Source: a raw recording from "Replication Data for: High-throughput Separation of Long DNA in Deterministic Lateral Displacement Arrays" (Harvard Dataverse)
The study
The authors pump stained, purified DNA through PDMS micropillar arrays whose rows are slightly shifted, and examine how DNA length, concentration and flow speed affect its sideways position at the outlet. There are no cells or enzymes; transport is passive.

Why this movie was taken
It is one of many recordings, not strict replicates, made to compare lateral distributions across DNA lengths, concentrations and pressures. Here 5 kbp fragments at 32.7 µg/mL (5x TE, 3% beta-mercaptoethanol, Pluronic; 22 °C) are driven at a listed 100 mbar, mean gap speed about 630 µm/s. Sample is fed along one side, beside DNA-free buffer; flow is inferred to run bottom to top. Single panel, outlet region: grey is widefield fluorescence of an intercalating YOYO dye on DNA; pillars are unstained (pitch about 18 µm, gaps 2.8 µm, row shift 1/50). 10x, 1.6 µm/pixel. 220 consecutive frames, 32.5 ms apart (exposure 31 ms), from 26.41 to 33.52 s of a 60 s recording; flow start unknown. Moving DNA is motion-blurred, and apparent pattern motion may be aliased. Light smoothing, fixed contrast, gamma 0.7.

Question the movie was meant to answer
Where across the array width does the DNA stream lie at the outlet under these conditions, and is it steady over time?

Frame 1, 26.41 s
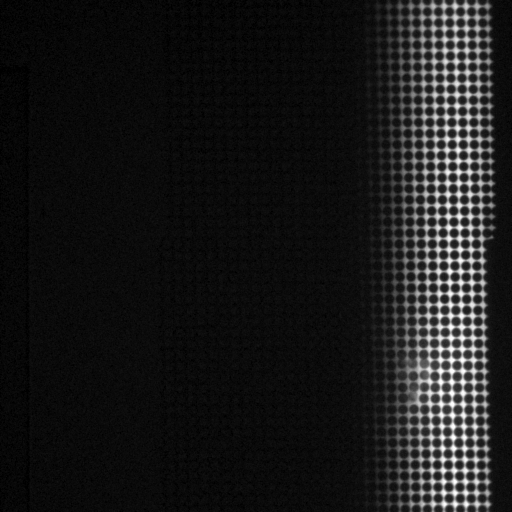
Purified 5 kbp DNA coils are carried through a pillar array by pressure-driven flow, next to DNA-free buffer. In a DLD array, each row's slight shift divides the flow in every gap into narrow lanes. Coils smaller than a critical size follow the lanes and keep their average lateral position ("zigzag"), while larger objects are bumped along the tilted pillar columns. The usual empirical rule for rigid spheres puts that size near 0.6 µm here. A relaxed 5 kbp coil is probably smaller, but concentration and shear could change how it behaves, which is what the experiment probes.

At this moment a DNA stream is already established at the outlet. YOYO signal fills the gaps of roughly the ten pillar columns nearest one side wall, peaks a few columns in from it, and fades over several columns into DNA-free buffer. The columns lean away from this wall in the inferred downstream direction, so if the sample was fed along this side, the DNA has been displaced little, as zigzag transport predicts. Diffusion and lane exchange probably soften the inner edge. A hazy patch lies over several pillars near that edge, perhaps DNA held above or below them or stuck to them; one frame cannot tell, nor show whether the stream is steady.

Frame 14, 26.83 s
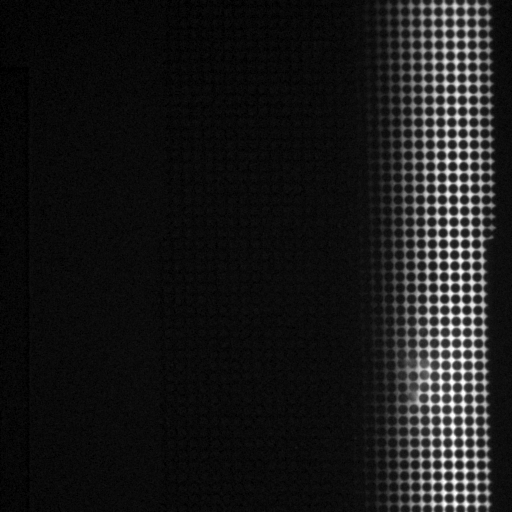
The DNA stream keeps flowing while holding its lateral position. Faint fluctuations of about 1 to 2 percent in the YOYO signal travel downstream along the gap lanes, the fastest at roughly 480 µm/s, as expected when local concentration varies slightly and coils carry that variation with them. Mid-lane DNA therefore advances about 200 µm in this 0.42 s, some 11 pillar rows, and DNA nearer the pillar surfaces trails behind. The profile still peaks a few columns from the side wall and fades inward over the same columns, so newly arriving DNA replaces what leaves at matching concentration. Diffusion alone would move a 5 kbp coil only about a micrometre or two in this time and would have no preferred direction.

The hazy patch stays over the same pillars with the same outline. This argues against a DNA aggregate carried by the flow and favours material stuck to the pillars or held above or below them. The DNA in the gaps around it shows no visible diversion.

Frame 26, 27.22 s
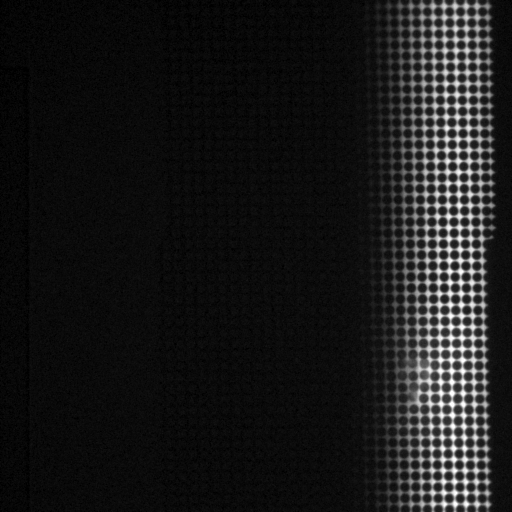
The DNA stream flows on in the same lateral band, with no displacement or widening. The moving fluctuations in its YOYO signal keep their speed; 0.81 s after the first frame, the fastest mid-lane DNA has advanced about 390 µm, nearly half the visible array, while the distribution stayed the same.

The stream's direction along the array is the better test of transport mode. Over the roughly 46 rows in view, a 1/50 row shift would carry fully bumped coils about 16 µm, almost one column, away from the side wall. Instead, the soft inner edge of the YOYO signal stays parallel to the wall to within about 3 µm along the whole visible length, crossing the tilted columns. Most coils therefore zigzag here; a weak sideways drift of a small fraction of the row shift would still escape notice over so short a stretch.

The hazy patch remains fixed, and the stream beyond it shows no lasting gap or deflection.

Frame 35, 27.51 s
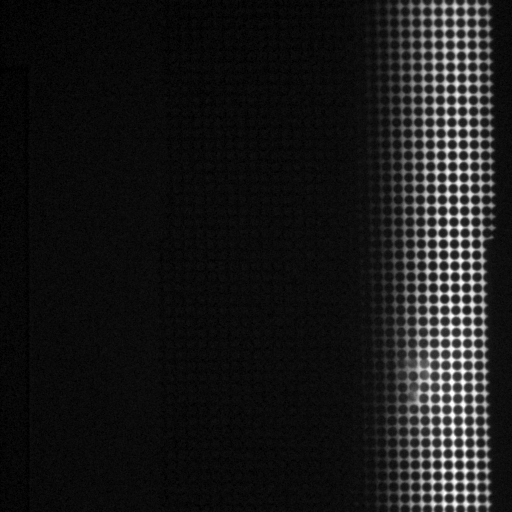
The DNA stream is still flowing and steady. YOYO signal keeps the same lateral profile and the hazy patch stays fixed. The fastest mid-lane DNA has travelled about 530 µm since the first frame, two thirds of the visible array.

The side wall offers another clue to transport mode. Partway along, it steps outward and a new pillar column begins, making room as the older columns tilt away. DNA enters the added gap beside the wall at once and within about four rows reaches roughly three quarters of its neighbour's brightness. Fully bumped coils would follow the older columns and tend to leave this space depleted, so its filling fits zigzag transport, although altered flow at the wall could also draw DNA in.

No bands or waves of concentration spanning many lanes appear. In other micropillar work, concentrated λ DNA forms such waves, and DNA shorter than the row-to-row distance does not (PMC10893274). A 5 kbp fragment is only about 1.7 µm long against 18 µm rows, and this solution is at roughly one fifth of the overlap concentration interpolated from measured coil sizes (PMC6432451), so these coils probably interact too weakly.

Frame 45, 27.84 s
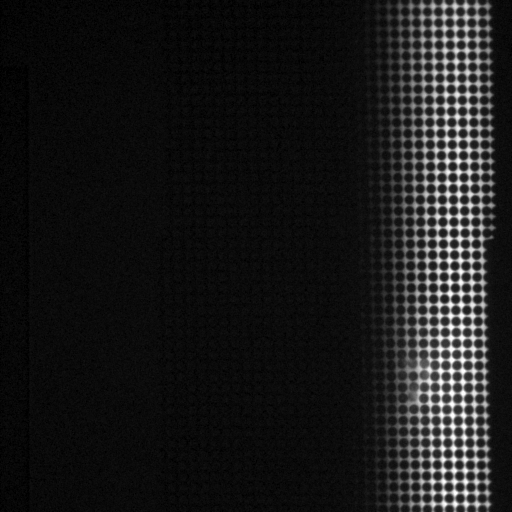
The DNA stream stays steady while it flows. YOYO signal keeps the same lateral profile, peaking a few columns from the side wall, and the added gap beyond the wall step remains filled. The hazy patch still sits on the same pillars, consistent with stuck or trapped material.

The speed of the moving fluctuations shows how unevenly fluid travels through the array. The fastest DNA covers roughly 480 µm/s, less than the listed 630 µm/s in the gaps, because fluid speeds up in each gap and slows in the wider spaces between rows. Fluid in the pockets behind pillars moves far more slowly. Assuming round pillars that fill the pitch apart from the gaps, I estimate an average over all the fluid of only about 220 µm/s. Since the first frame, mid-lane DNA has therefore advanced about 690 µm, most of the visible array, but average fluid only about 320 µm. The mid-lane stream has nearly been renewed, whereas much DNA in the pockets was probably already in view at the start.

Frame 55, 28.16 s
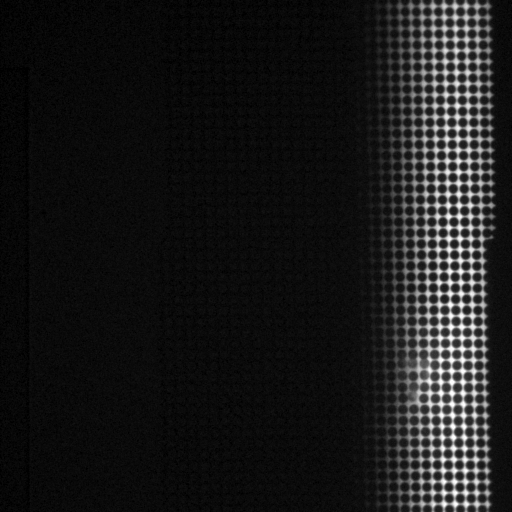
The DNA stream keeps flowing without visible change in its lateral profile beside the side wall. The fluctuations in the gap lanes still move downstream at the same speed, so a stalled stream can be ruled out; since the first frame the fastest DNA has advanced about 840 µm, one visible array length. Diffusion alone would have spread the coils only 2 to 3 µm, well below one pillar spacing, so a fixed inner edge by itself says little about flow.

Renewal also protects the signal from photobleaching, since mid-lane DNA spends less than two seconds in view. The hazy patch, which does not travel, would be expected to fade if it were stuck DNA and bleaching were fast. It does not dim noticeably over 1.75 s, so either bleaching is slow, the patch's material is photostable, or its DNA exchanges with the passing stream.

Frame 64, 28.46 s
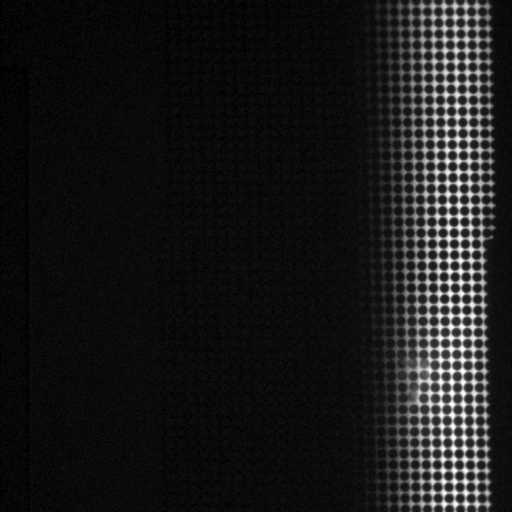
The DNA stream again shows no lasting change as it flows: YOYO signal keeps its band beside the side wall, and the hazy patch stays on the same pillars. The fastest DNA has now advanced about one visible array length and a fifth since the first frame, and average fluid, by my estimate, about 450 µm, just over half of it. The steady profile therefore begins to show a steady supply.

The inner edge says more about the stream's earlier history. The DNA signal fades over roughly five columns, about 90 µm. With a diffusion coefficient near 2 µm²/s, my rough estimate for a 5 kbp coil, free diffusion would take several minutes to blur a sharp boundary that much, corresponding to several centimetres of travel at the average speed. That is an upper limit, because flow through the gaps can magnify each random step. A boundary already broad at the inlet could also contribute. These frames cannot separate those sources.

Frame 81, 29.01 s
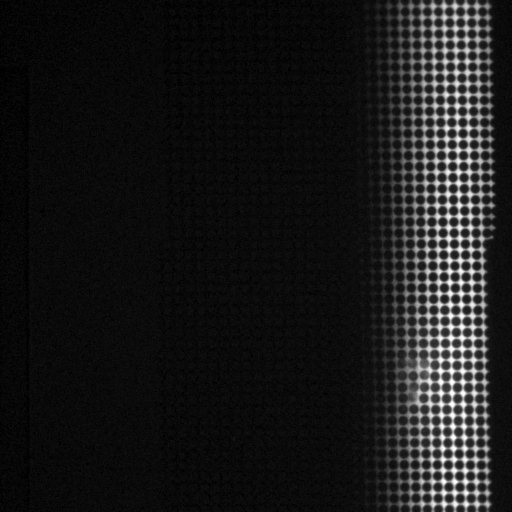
The DNA stream flows on in the same lateral band, and the hazy patch keeps its place and outline. Mid-lane DNA, at roughly 480 µm/s, has passed through the visible array about one and a half times since the first frame; average fluid has by my estimate covered about 570 µm, roughly two thirds of it. A steady supply is now the natural reading.

The dark remainder of the array is also informative. A row shift adds displacement over the whole device, so coils that had bumped consistently upstream should arrive well away from the feed-side wall. No second YOYO band appears there, and the signal simply fades into buffer. If the sample entered along this wall, most detectable coils have therefore stayed in or close to zigzag transport throughout, not just over the rows in view. A very dilute displaced fraction could still fall below detection, and a small net drift shared by all coils would shift the single band without creating a second one.

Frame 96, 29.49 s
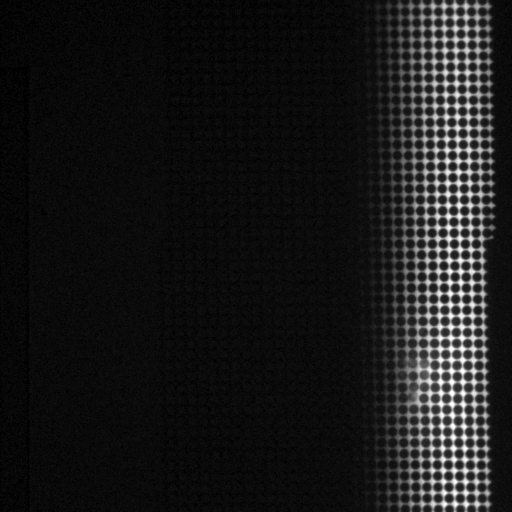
The DNA stream does not visibly change as it flows: YOYO signal keeps the same lateral profile and soft inner edge, and the hazy patch stays on the same pillars. Even average fluid has by my estimate advanced about 680 µm since the first frame, roughly four fifths of the visible array, and mid-lane DNA has gone about twice as far, so the steady profile reflects a constant supply.

Coil relaxation may help explain this steadiness. Scaling from measurements on longer DNA in other work, I estimate that a 5 kbp coil relaxes in a few milliseconds, while travelling from one pillar row to the next takes about 40 ms in the fast mid-lane and about 80 ms on average. Shear in a gap could deform each coil, but it would probably recover before the next gap, so stretching would not build up along the array. Long DNA relaxes far more slowly and can carry deformation between rows. Individual coil shapes are not resolved here, so this remains an inference.

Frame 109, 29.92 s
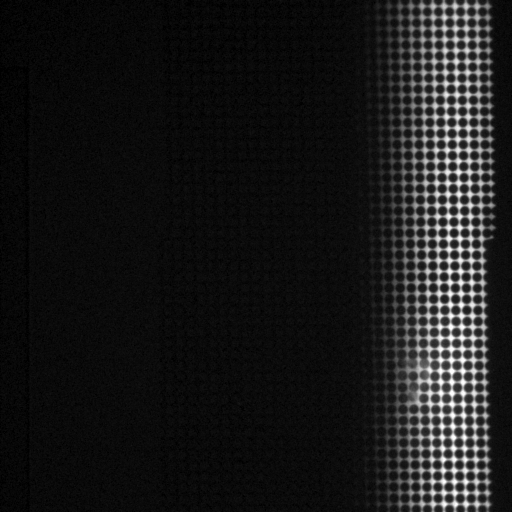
The DNA stream again shows no lasting change: YOYO signal keeps its lateral band and soft inner edge, and the hazy patch stays on the same pillars. Average fluid has by my estimate advanced about 770 µm since the first frame, nearly the visible array, and mid-lane DNA about twice that. Nearly all the DNA first seen in the lanes has been replaced by material with the same lateral distribution.

Toward the side wall the stream thins: the outermost gaps reach only 50 to 60 percent of the peak. Gaps next to the wall collect less out-of-focus light, but that is not the main cause, because in recordings of the same array at 500 and 1000 mbar the wall gaps are nearly as bright as the peak. DNA also moves more slowly along the wall, at roughly 310 µm/s where the outer gap is wide and far less in the newly added gap, so flow there is altered. A weak net drift of coils away from the wall, built up upstream, or DNA-poor fluid along the wall could both produce the dip. Full bumping would also make the depleted zone widen downstream with the tilted columns; here the band stays parallel to the wall, which still favours mostly zigzag transport.

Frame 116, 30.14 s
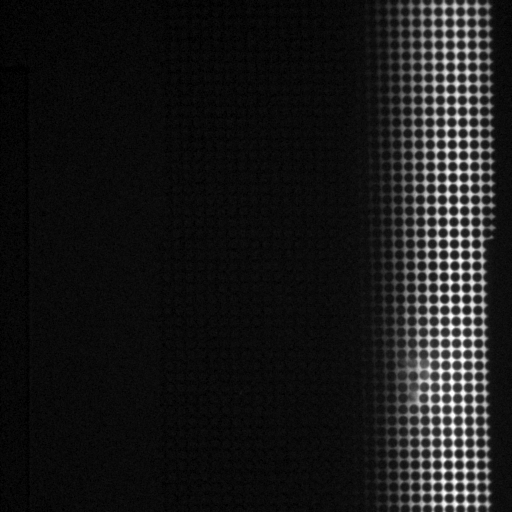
The DNA stream stays steady as it flows: YOYO signal keeps its lateral profile beside the side wall, and the hazy patch keeps its place and outline. By my estimate even average fluid has now advanced about 820 µm, the full visible array.

The sheer number of coils explains why the signal is so smooth. At the listed concentration, undiluted sample holds roughly six 5 kbp coils per cubic micrometre, so each bright gap reports an average over many molecules. The fluctuations that travel with the flow are accordingly small, between one and two percent, probably slight unevenness in how many coils each parcel of fluid carries. Individual coils that bumped or switched lanes would go unseen. The unchanging profile therefore shows that the population's lateral distribution is stable. It does not show that every coil follows the same zigzag path.

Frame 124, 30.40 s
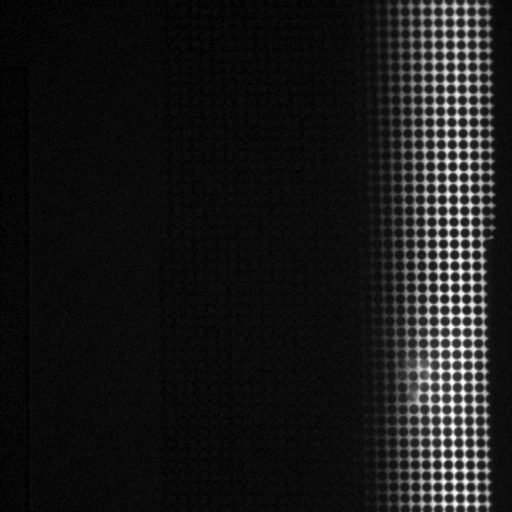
The DNA stream stays steady: YOYO signal keeps the same lateral profile and soft inner edge, and the hazy patch stays on the same pillars. My estimate of the average fluid advance (about 880 µm) now slightly exceeds the visible array, and mid-lane DNA has crossed it more than twice. Most of the DNA first seen should have left, although coils travelling close to pillar surfaces lag.

The lanes are probably not fixed tracks. A coil spends perhaps 10 ms in a gap, enough to diffuse about 0.2 µm, several times the average lane width. Because each gap squeezes an 18 µm pitch of flow into 2.8 µm, that small step could become a lateral shift of about 1.3 µm when the lanes fan out again. Random steps of this kind would broaden the stream far faster than free diffusion. In other DLD work, diffusion also makes the average sideways drift vary gradually with particle size and flow speed (PMC7559514), so it may do more than broaden.

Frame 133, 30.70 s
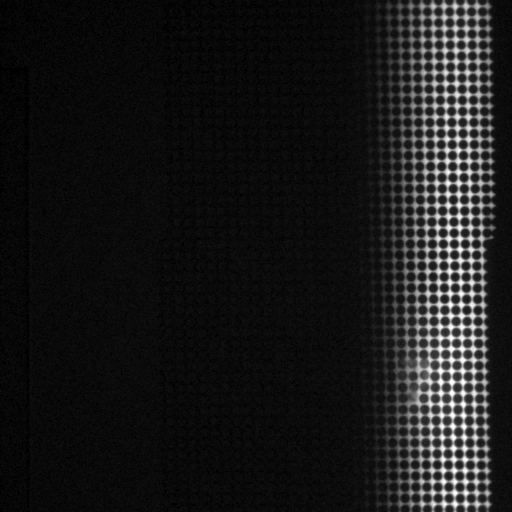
The DNA stream keeps the same lateral distribution while the hazy patch stays on the same pillars. In this 0.30 s the fastest DNA moves on by about eight pillar rows, and average fluid by three to four.

The amplified spreading can be compared with the inner edge. If each gap randomly shifts a coil by about 1.3 µm, a sharp boundary would need roughly 700 rows, or 13 mm of array crossed in about a minute, to become a fade five columns wide. That is a plausible device length, though its actual length is not given. Companion recordings of the same array test the idea: the fade is about 120 µm wide at 20 mbar, 90 µm here and 70 µm at 500 mbar. It narrows with speed, as spreading by diffusion should, but only about 1.3-fold for each roughly fivefold rise in speed, where simple diffusion from a sharp boundary predicts about 2.4-fold. Diffusion therefore probably contributes alongside another source, such as a boundary already soft at the inlet. Over the roughly 46 rows in view, any of these would broaden the edge by only a few percent, so the absence of visible widening is expected.

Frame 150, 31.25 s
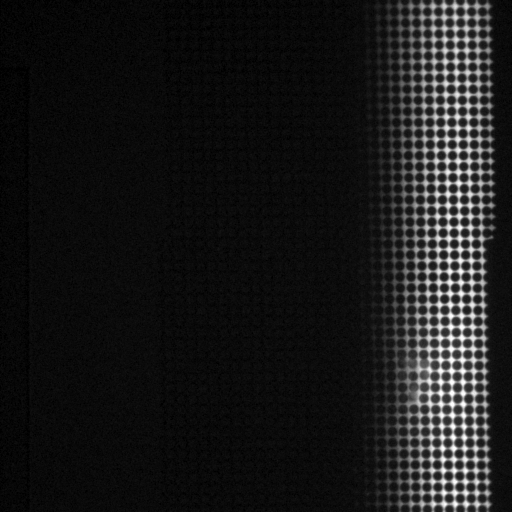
The DNA stream does not visibly change over this 0.55 s: YOYO signal keeps the same peak and soft inner edge beside the side wall while its fluctuations keep moving downstream. Average fluid has by my estimate advanced just over 1 mm since the first frame, about 1.3 visible array lengths.

The hazy patch also persists, and its form hints at where the material sits. Pillars inside it look grey rather than dark, while the gaps between them remain recognisable. Solid pillars should exclude DNA, so the added signal probably comes from stained material above or below them, perhaps where a pillar is poorly sealed to its facing wall. Companion recordings support this: the same pillars light up again whenever the stream covers them, more strongly at 20 mbar where it is broader, and are largely dark at 500 and 1000 mbar where it lies closer to the wall. The material is therefore probably DNA exchanging with the passing stream rather than a permanent deposit. A plug filling the gaps should divert flow and could leave a DNA-poor wake; none is visible downstream, so those gaps probably remain largely open.

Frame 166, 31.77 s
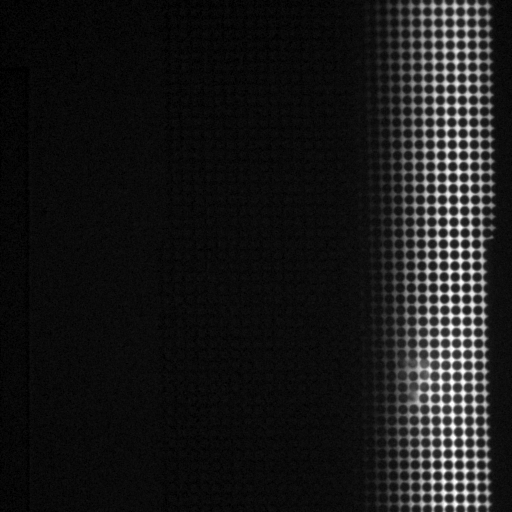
The DNA stream stays steady over this 0.52 s: YOYO signal keeps its peak beside the side wall and its soft inner edge, and the hazy patch neither moves nor dims. The fluctuations carried along the lanes travel as fast as in the first second, so flow speed, and probably driving pressure, has been constant too.

What fixes the stream's place can be narrowed. At these speeds inertia is negligible (I estimate a Reynolds number of a few thousandths), so the fluid's own lanes depend on pillar geometry and not on speed. Coils that diffuse and deform need not obey that rule. In companion recordings of the same array at this concentration, the stream is broader and peaks farther from the wall at 20 mbar, and is narrower and peaks about one column from it at 500 mbar. Pressure therefore matters, whether through longer diffusion times, a weak net drift, or a different sharing of the inlet between sample and buffer. The fixed inner edge here suggests that all of these were stable when this DNA travelled down the array, with no sign of a progressively clogging inlet.

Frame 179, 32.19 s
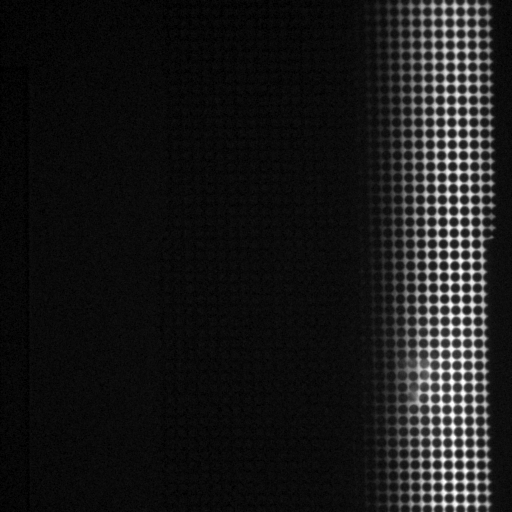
The DNA stream remains steady over this 0.42 s. YOYO signal keeps its lateral profile and soft inner edge beside the side wall while DNA flows on, and the hazy patch stays on the same pillars without growing or shrinking. Average fluid has by my estimate advanced about 1.3 mm since the first frame, roughly 1.6 visible array lengths.

The patch's constancy also bears on DNA capture. At undiluted concentration I estimate that about 10,000 coils pass through each gap per second for every micrometre of channel depth, and perhaps half that here in the fading part of the stream. If even one percent of the passing coils had stuck over these 5.8 s, the added signal would approach that of the DNA normally filling the space between neighbouring pillars, yet the patch has changed by less than about one percent. Lasting capture is therefore probably very rare, perhaps because Pluronic coats the surfaces, and the patch more likely holds DNA that enters and leaves in balance. Bleaching could mask some growth, and material above or below the pillars might meet little passing DNA.

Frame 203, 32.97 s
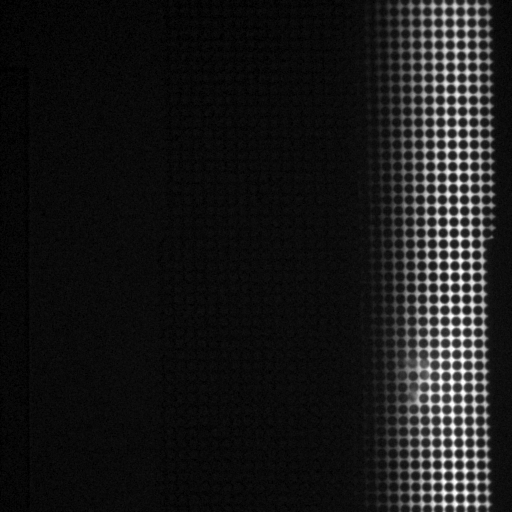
The DNA stream stays in its lateral band over this 0.78 s. YOYO signal still peaks a few columns from the side wall and fades inward over the same columns, its fluctuations keep moving downstream at the same speed, and the hazy patch is unchanged. Average fluid has by my estimate advanced about 1.4 mm since the first frame, roughly 1.8 visible array lengths, so the frames answer the movie's question consistently: at the outlet the stream hugs this wall and is steady over about 6.6 s.

Coil size and softness may explain this together. From measured coils of similar length (PMC6432451) I estimate a resting diameter of 0.4 to 0.5 µm, only modestly below the roughly 0.6 µm threshold. Near pillar surfaces, shear of perhaps 1,000 per second acting on a coil that relaxes in milliseconds could stretch it along the flow and narrow it across the lanes. That would probably push the coils further into zigzag transport, and the narrower, more wall-hugging stream in the companion recording at 500 mbar would fit, although less time for diffusion would fit too. Coil shapes are not resolved here.

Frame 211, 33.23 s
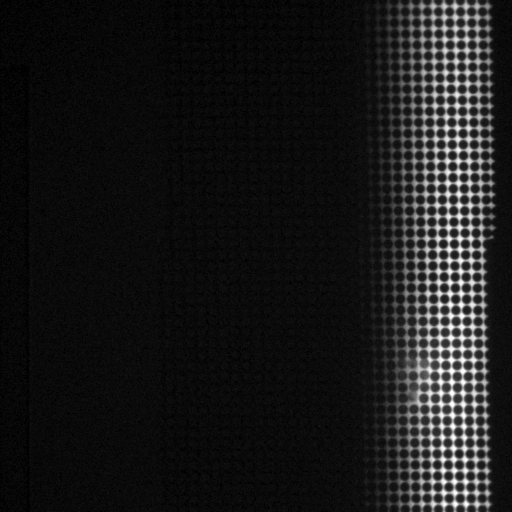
The DNA stream does not visibly change over this 0.26 s. YOYO signal keeps its peak a few columns from the side wall and its soft inner edge, and the hazy patch stays on the same pillars. Mid-lane DNA moves on by about seven pillar rows and average fluid by about three, so this interval confirms the steadiness without testing it much further.

The estimated coil size also says how crowded the solution is. About six coils per cubic micrometre, each 0.4 to 0.5 µm across, would fill only some 20 to 40 percent of the volume even in undiluted sample. The coils are therefore below overlap, in line with an overlap concentration of about 150 µg/mL calculated from measured coil sizes for 5.9 kbp DNA (PMC6432451): they collide often but entangle little, and each responds to the flow largely as an individual. That fits the absence of visible concentration waves, although a single recording cannot show how the stream would behave at higher concentration.

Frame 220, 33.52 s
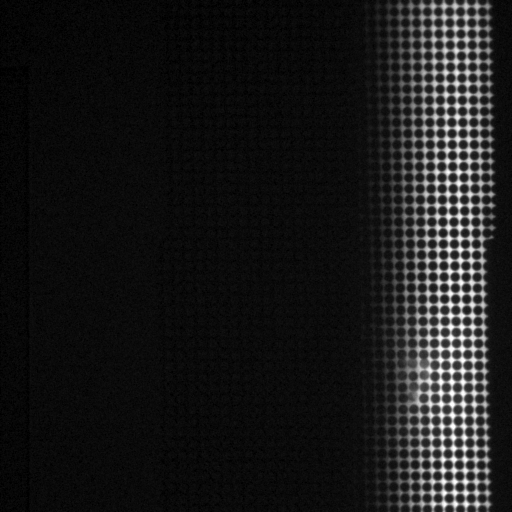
The DNA stream ends the movie as it began: still flowing, with YOYO signal peaking a few columns from the side wall and fading softly inward over this 0.29 s. The hazy patch also keeps its place and brightness, as expected of a fixed spot where stream DNA gets above or below the pillars.

Over the full 7.1 s, average fluid has by my estimate advanced about 1.6 mm, roughly 1.9 visible array lengths, and the fastest mid-lane DNA, at about 480 µm/s, roughly four. A population renewed at least about twice without shifting, and lacking a second band farther in, is best explained by short, probably unentangled coils that stay below the critical size and mostly zigzag.

The flow is seen in the small fluctuations that the lanes carry downstream at a constant speed, so this is a steady stream and not a stalled one. Zigzag need not be perfect, however: the dip beside the wall leaves room for a weak net drift that built up upstream. Drift over tens of seconds also falls outside this window, and this recording alone cannot show the effects of DNA length, concentration and pressure.

